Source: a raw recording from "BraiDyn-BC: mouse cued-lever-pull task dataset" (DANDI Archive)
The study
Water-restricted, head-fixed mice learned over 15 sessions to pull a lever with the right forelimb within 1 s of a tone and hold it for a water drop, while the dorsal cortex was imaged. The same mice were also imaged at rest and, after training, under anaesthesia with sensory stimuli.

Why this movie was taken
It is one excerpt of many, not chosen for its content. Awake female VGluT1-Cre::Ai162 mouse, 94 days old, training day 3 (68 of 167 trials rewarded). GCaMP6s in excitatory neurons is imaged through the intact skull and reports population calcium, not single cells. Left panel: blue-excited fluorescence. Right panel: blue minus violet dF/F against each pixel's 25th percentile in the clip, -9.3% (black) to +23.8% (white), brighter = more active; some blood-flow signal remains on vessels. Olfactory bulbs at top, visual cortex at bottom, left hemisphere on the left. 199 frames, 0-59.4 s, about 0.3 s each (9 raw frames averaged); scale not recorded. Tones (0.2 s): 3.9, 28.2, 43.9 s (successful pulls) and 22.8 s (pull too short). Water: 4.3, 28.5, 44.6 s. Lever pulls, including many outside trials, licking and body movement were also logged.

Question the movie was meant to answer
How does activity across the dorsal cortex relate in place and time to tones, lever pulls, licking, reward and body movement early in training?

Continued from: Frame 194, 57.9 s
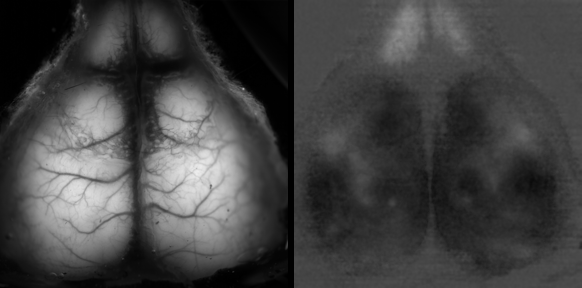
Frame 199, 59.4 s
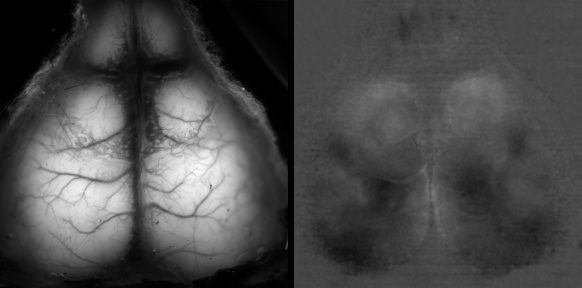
The cortex comes out of its low by briefly switching on a paired anterolateral frontal motor band, distinct from the earlier medial frontal states, about 14 s after the last water. Frontal cortex recovers first at 58.2 s. By 58.5 s strong activity, 13-14% above baseline, runs from frontal motor cortex into lateral, probably orofacial and barrel, cortex, reaching furthest back on the right, while limb-parietal and visual cortex stay low. In other mouse studies anterolateral motor cortex helps plan licking (PMC8285666), but no lick or pull is logged between 56.8 and 59.3 s and body movement is low. Whisking, facial movement, a lick that misses the spout or internal preparation therefore fit better than licking itself.

The band largely fades by 58.8 s, at or beyond the fast limit of GCaMP6s decay. Blood flow is an unlikely cause, because the jump is almost wholly in the blue-excited signal with the violet-excited signal nearly flat; the brain does shift very slightly at 58.5 s. A right barrel focus outlasts its left partner, and limb and visual cortex reach a deep low by 59.1 s. At 59.4 s, around a single lick contact at 59.3 s, these lows lift as frontal and retrosplenial cortex rise modestly, though bright vessel edges inflate the midline. The olfactory bulbs fade by 58.5 s, so sniffing need not accompany this burst.

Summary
The dorsal cortex of this awake mouse works as linked networks: thalamic input drives sensory areas, motor areas drive movement, and callosal axons couple the hemispheres. Population calcium in excitatory neurons moved repeatedly through three states that follow the mouse's own behaviour. In the first, paired limb somatosensory-parietal cortex was active around quieter probable barrel patches whenever the mouse pulled or licked, strongly after rewarded pulls (5.4, 46.5 s) but also in untimed pull bouts (12.9, 33.9, 40.2, 57.0 s). In the second, most cortex fell toward or below baseline, often within 1-2 s of the last pull or lick (10.5, 37.5, 53.1 s). In the third, 2-3 s into a pause, medial frontal cortex rose while limb cortex sank (15.6, 21.3-22.2, 38.4, 43.8, 54.0-54.9 s); retrosplenial cortex joined weakly, then rose sharply as licking or pulling resumed. Bilateral bouts probably reflect limb, postural and orofacial feedback, and lows its withdrawal. Visual cortex joined either side, as at 19.2 and 37.2 s. The olfactory bulbs tended to trail licking and pulling by 1.2-1.5 s. Blood flow or movement shows clearly on midline vessels, but the fastest cortical swings lie almost wholly in the calcium-sensitive channel.

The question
The movie answers this largely for movement and only partly for the tone. Limb cortex tracked pulls and licks with about 0.6 s delay (correlation about 0.7), averaging 10-13% above baseline around active periods and near zero in pauses, and hindlimb-trunk activity followed body movement in 2 s bins (correlation 0.80-0.85). At all seven bout onsets after a pause of a second or more, frontal and retrosplenial cortex rose first, within about 0.3 s, and limb cortex followed, whether a tone came (4.2, 23.1, 28.5, 44.1 s) or not (16.5, 39.0, 55.2 s). Reward is not needed for onset, but long drinking and repeated pulls prolong it. Each tone here was followed by licking within about 0.1 s, so its own effect cannot be isolated. In the same mouse on day 1, eleven missed tones were still followed by a retrosplenial rise of about 8% within 0.6 s, so a tone-linked component, direct or through small sound-triggered movements, is likely. Pulling and licking overlap too much in one minute to separate from each other.

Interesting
1. Limb cortex sank while medial frontal cortex rose 2-3 s after the last pull or lick, and this state usually lasted until the next bout (15.3-16.2, 21.0-22.8, 38.4-38.7, 43.5-43.8, 54.0-54.9 s). It could be stillness or preparation. I am fairly sure of the pattern, unsure of its meaning. Asking across sessions whether its strength predicts the next pull's time, then silencing secondary motor cortex, would test this.

2. Right limb-parietal activity sometimes exceeded or led left (26.7-27.0 s, and 44.4 s, before the logged pull), although the right limb pulls. Left-limb bracing could explain this. I am moderately sure of the asymmetry, less of its cause. Tracking both forelimbs on video, or restraining the left, would test it; the asymmetry may also fade with training.

3. A frontal band lit up for one frame at 58.5 s with no lick or pull logged, and similar territory plunged at 3.6, 25.8 and 37.5 s. These are nearly absent from the violet-excited signal, which argues against blood flow, yet they approach the limit of the sensor's speed and some coincide with tiny brain shifts. My confidence that they are neural is moderate. Whisker and face video, with a calcium-independent fluorophore control, would test this.

